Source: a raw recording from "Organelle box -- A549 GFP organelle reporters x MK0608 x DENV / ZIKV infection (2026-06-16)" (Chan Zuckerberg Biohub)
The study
Live human A549 lung adenocarcinoma cells carrying a GFP organelle marker and an mCherry virus reporter are filmed with or without dengue or Zika virus, and with MK-0608, a chemical inhibitor of viral genome replication, or its solvent DMSO.

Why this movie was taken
It is one of 16 fields of the dengue plus MK-0608 (30 µM) condition; the collection compares it with dengue plus DMSO and with uninfected cells under either treatment. Top left: GFP-G3BP1, a stress granule marker (maximum projection, perhaps not spanning the whole cell depth). Top right: label-free phase, one plane. Bottom left: mCherry pAL40, the dengue sensor; from general knowledge, not the record, such sensors are anchored in the endoplasmic reticulum and move into the nucleus once cut by viral protease. Bottom right: merge, GFP green, mCherry magenta. Spinning-disk confocal, 0.353 µm per pixel, fixed contrast, gamma 0.7; the brightest parts can saturate. Only 4 frames, at 0, 6, 12 and 18 h after the first; filming began a few hours after virus was added, dose not given. Cells can move, divide or detach unseen between frames. No correction for bleaching, drift or focus was added.

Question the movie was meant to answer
In dengue-exposed cells given MK-0608, do the distributions of the sensor and of G3BP1 change over 18 h, and in which cells?

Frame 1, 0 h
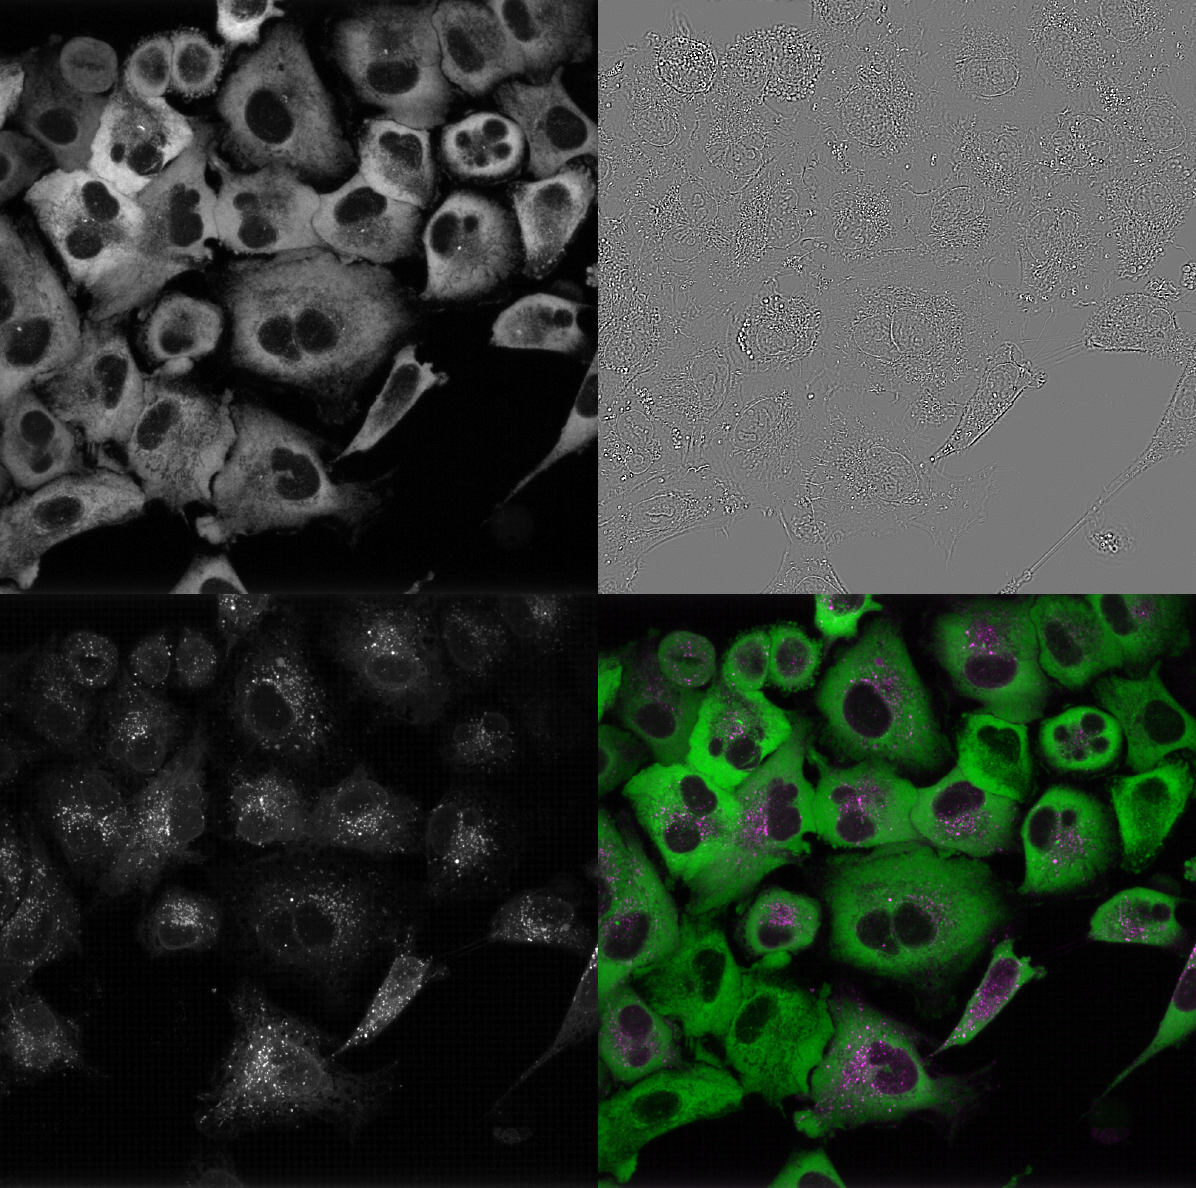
Dengue brings in a positive-strand RNA genome that A549 ribosomes translate at the endoplasmic reticulum. The viral protease NS2B-NS3 cuts the resulting polyprotein, and the polymerase NS5 copies the genome. MK-0608, a nucleoside analogue, is known to stop that copying, so incoming genomes may still yield a little protein but should not amplify. The sensor asks whether enough protease builds up to release mCherry into the nucleus. G3BP1 asks whether cells stall translation and condense mRNA into stress granules, as double-stranded viral RNA can trigger through PKR.

At this first time point, neither response is evident. G3BP1 is spread through the cytoplasm and kept out of nuclei, as in unstressed cells; the one or two small bright spots beside some nuclei are too few to make a convincing stress granule response. The sensor sits in perinuclear puncta over a faint cytoplasmic haze, with nuclei mostly dimmer. The puncta are probably mCherry held in lysosomes, where it resists degradation. Several cells show almost no sensor, so they cannot report infection either way.

Many cells have lobed or multiple nuclei, one with about four, suggesting earlier failed divisions of unknown cause. A rounded cell with a central band is probably in mitosis, so the culture is still cycling.

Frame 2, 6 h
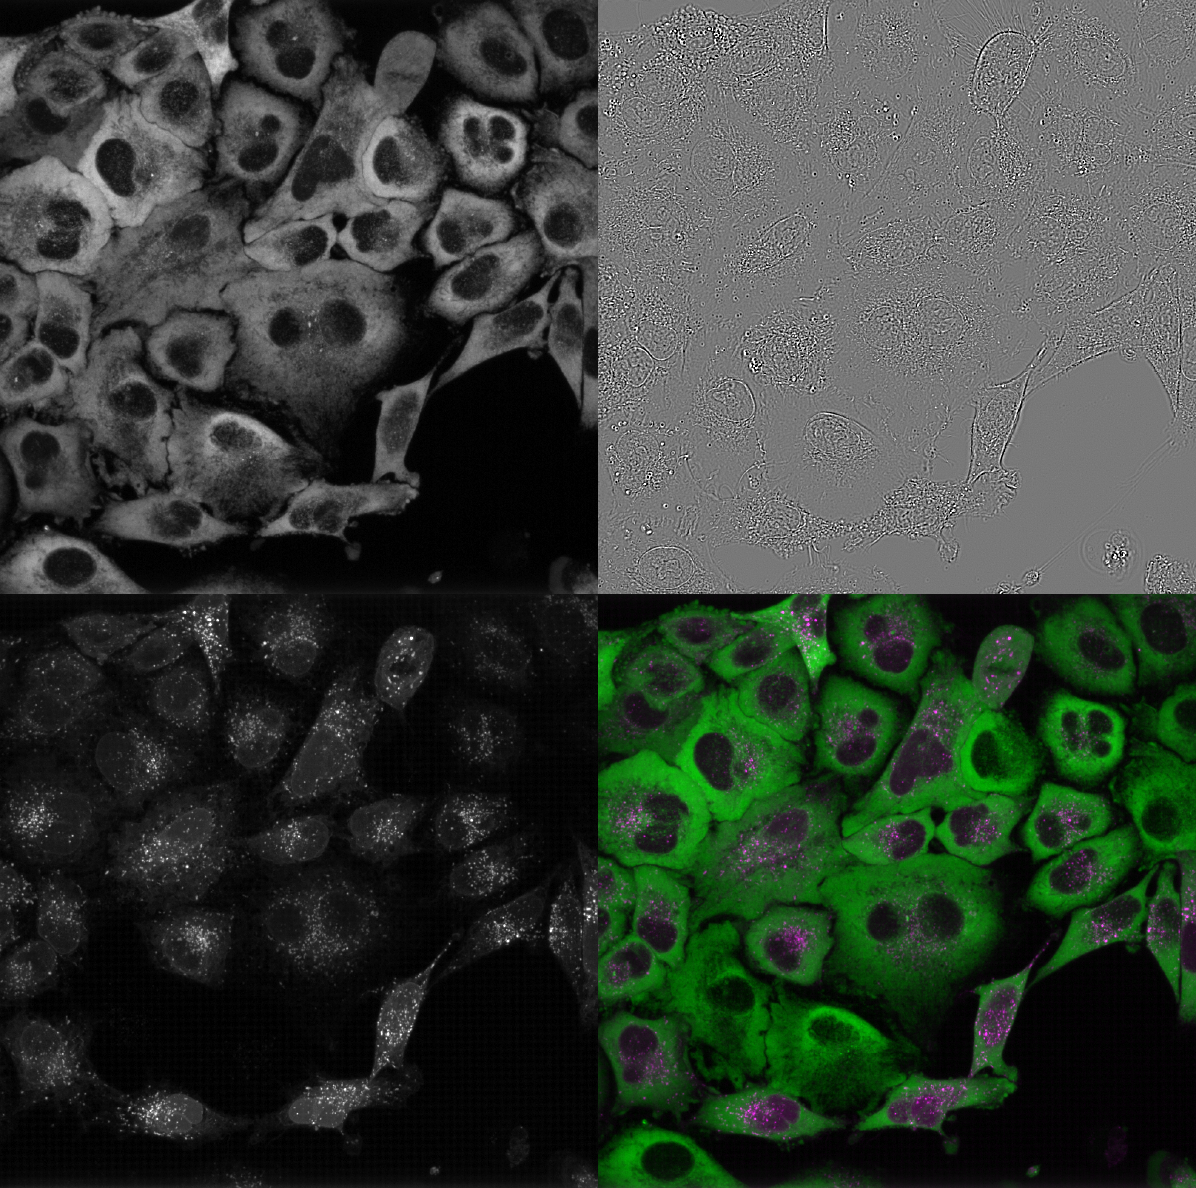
Six hours on, neither reporter shows a clear infection response. G3BP1 remains diffuse in the cytoplasm, without stress granule clusters, so there is no sign of the mRNA condensation that accompanies a strong translation block. Most sensor is still in perinuclear puncta. Nuclear mCherry has crept up: typical nuclei rise from about three quarters of their cytoplasmic haze at 0 h to about equal, and a few, including two neighbouring cells at the free edge, match or exceed it. Uninfected cells reach the same nuclear-to-cytoplasmic ratios, up to about twofold, so this may be a little cleaved or free mCherry but is not convincing translocation. Blocked genome copying would fit this, but so would cells that were never infected, or an infection still too young.

The culture stays active. A newly rounded cell has G3BP1 throughout except for a dim central band, probably chromosomes at metaphase after nuclear envelope breakdown. Other cells have shifted and spread, while the four-nucleus cell and the large binucleate cell persist, so multinucleation has not been lethal here.

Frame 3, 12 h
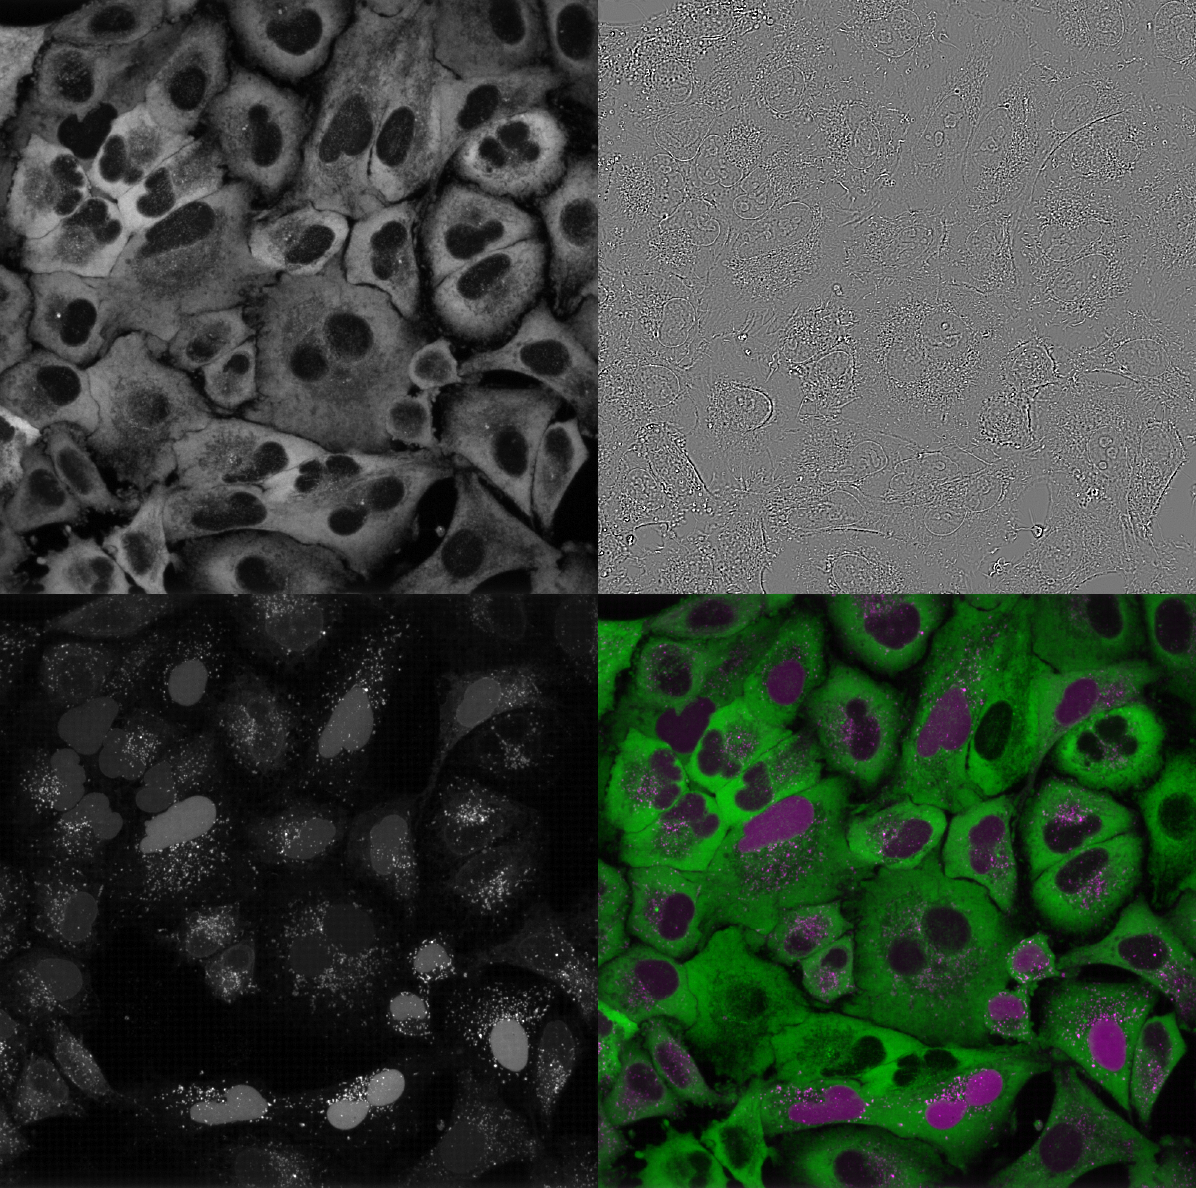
The sensor has now changed clearly: mCherry fills the nuclei of roughly eight to ten cells, well above their cytoplasm, which fits viral protease cutting it from the ER. About as many more, mostly in a cluster of lobed-nucleus cells, show a weaker nuclear rise. The large cell with the elongated nucleus, left of centre, stayed in place and its nuclear mCherry rose nearly threefold while its cytoplasmic haze fell. Its 6 h haze lay within the uninfected range, so only the present rise is secure. The response is patchy. The four-nucleus cell's nuclei stay dark and the large binucleate cell's only faint, despite sensor puncta in both.

No nucleus in two uninfected fields, one with MK-0608, reaches such filling at this time, so virus-independent cleavage is unlikely. MK-0608 has therefore probably not prevented protease build-up in every cell, through incomplete inhibition or translation of incoming genomes. It does seem to delay it: in two untreated dengue fields most sensor-bearing nuclei are already filled.

G3BP1 stays diffuse even in responding cells, with only isolated spots. Granules are reported absent in dengue-infected cells (PMC6613768), so this does not argue against infection. Meanwhile, cells have filled most of the gap, including responders. Two small rounded cells with matching nuclear mCherry lie where one sensor-rich spindle cell lay at 6 h, so they are probably its daughters.

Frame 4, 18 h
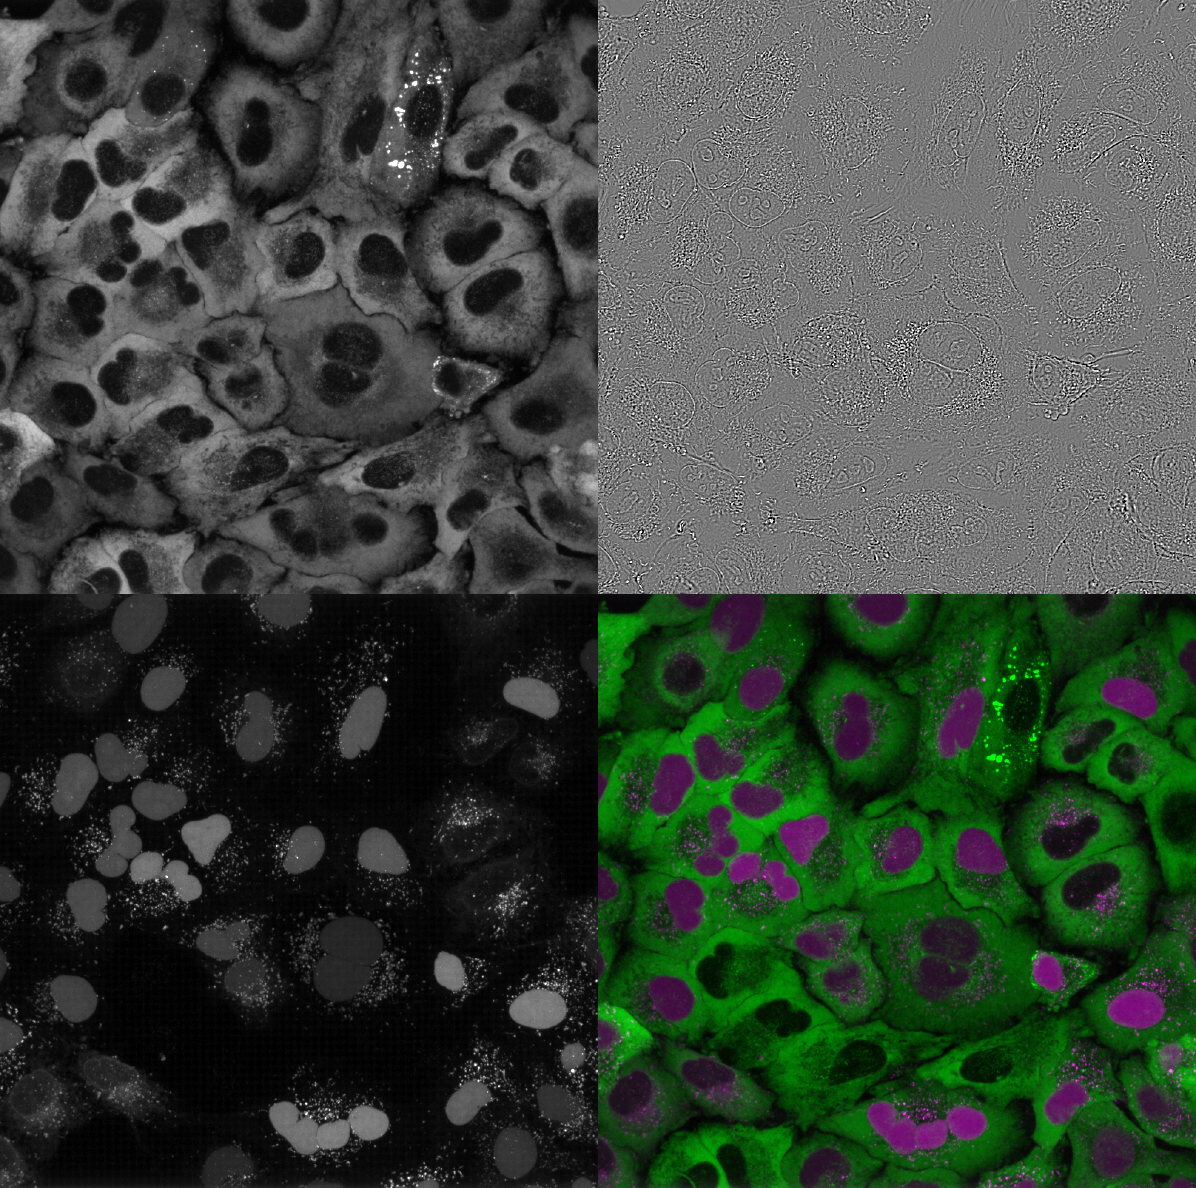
Sensor release has become widespread: roughly thirty cells now concentrate mCherry in their nuclei, about three times the strong responders at 12 h, because the weakly raised cluster has filled too. Around filled nuclei the cytoplasmic haze has nearly gone while puncta remain, as expected if the ER pool was cut and imported but the presumed lysosomal mCherry cannot move. The large binucleate cell's nuclei have about doubled. Uninfected cells, with or without MK-0608, still show no such filling, so dengue protease is the likely cause, and MK-0608 has not kept it below the sensor's threshold here. The adjoining pair at right still holds its sensor in puncta with dark nuclei, so these cells are uninfected, inhibited or later responders.

G3BP1 has condensed strongly in one elongated cell near the top, probably as stress granules. That cell carries almost no sensor, so its infection status is unknown, while its responding neighbour stays diffuse. Two responders also have fine G3BP1 spots: one near the upper edge, scattered through its cytoplasm, and a small one beside the binucleate cell, along its edge. The latter is probably one of the rounded cells from 12 h, now spread rather than detached.

Two single-nucleus cells now occupy the four-nucleus cell's place, perhaps after an unseen division.

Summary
Dengue RNA is translated at the ER, where the viral protease cuts the polyprotein. MK-0608 should stop genome copying, leaving only protein from incoming genomes. The sensor reports protease by releasing mCherry into nuclei, and G3BP1 reports mRNA condensing into stress granules.

At 0 h, sensor was mostly in perinuclear puncta and G3BP1 was diffuse. At 6 h, a few nuclei carried faint mCherry haze, within the uninfected range. By 12 h, eight to ten cells had clearly mCherry-filled nuclei and about as many were weakly raised; by 18 h roughly thirty were filled. This delayed, cell-by-cell rise fits protease accumulating past a threshold. Two uninfected fields showed no such filling at any time, which argues against virus-independent cleavage or free mCherry. Cytoplasmic haze emptied around filled nuclei but puncta persisted, so part of the mCherry is probably lysosomal and not released.

G3BP1 stayed diffuse in nearly every cell, including most responders. One cell formed large granules by 18 h. Cells meanwhile probably divided, moved and filled the gap, with no obvious widespread death.

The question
Largely answered for the sensor. mCherry moves into nuclei in some cells by 12 h and in most clearly sensor-bearing cells by 18 h. An adjoining pair of sensor-bearing cells stays dark-nucleated through both frames, and sensor-poor cells cannot be scored. The share of scored sensor-bearing nuclei above three times their cytoplasm was 8 of 40 at 12 h and 22 of 35 at 18 h here, and 8 of 60 then 30 of 58 in a second field of this well. Dengue plus DMSO gave 34 of 40 and 28 of 33 by 12 h in two fields, and 35 of 40 and 34 of 38 at 18 h. Uninfected cells, one DMSO and one MK-0608 field, gave none. MK-0608 thus seems to delay the response rather than prevent it, though each condition is one well. Its reported half-effective dose against flaviviruses is 5 to 15 µM (PMC4862633), so incomplete block at 30 µM is plausible.

G3BP1 does not change in most cells. The exceptions at 18 h are one sensor-poor cell with large granules and two responders with fine spots. Untreated dengue fields have more granule-bearing cells, some of them responders, and the uninfected fields have no large granules, so granules probably follow dengue exposure in a minority.

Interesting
1. *Stress granules in a non-reporting cell.* What is probably the same sensor-poor cell is diffuse at 12 h and full of G3BP1 granules at 18 h, while its responding neighbour stays diffuse. Similar granules in untreated responders make unreported infection plausible, but a response to a neighbour or independent stress remains possible. The granules are fairly certain, the cause is not. Stain for dsRNA, NS3, phosphorylated eIF2α and a second granule marker.

2. *Four nuclei, then two cells.* The four-nucleus cell persists to 12 h, and at 18 h two single-nucleus cells occupy its place, both with dark nuclei. Its chromosomes may have been regrouped by one division, but replacement by migrating cells is possible. Confidence is low. Film every 10 minutes with a DNA dye and measure DNA content.

3. *A responder with a row of nuclei.* At 6 h two sensor-rich edge cells near the lower gap nearly touch through thin processes. At 12 h G3BP1 runs between their two groups of bright nuclei without a visible border, yet one group is about 30% dimmer; at 18 h one cell there holds four or five lobes of nearly equal brightness. This suggests cytoplasm newly shared, by fusion or failed cytokinesis, but nuclei gathering within one cell is possible. Confidence is low. Use membrane labels, mixed-label co-culture and frequent imaging.

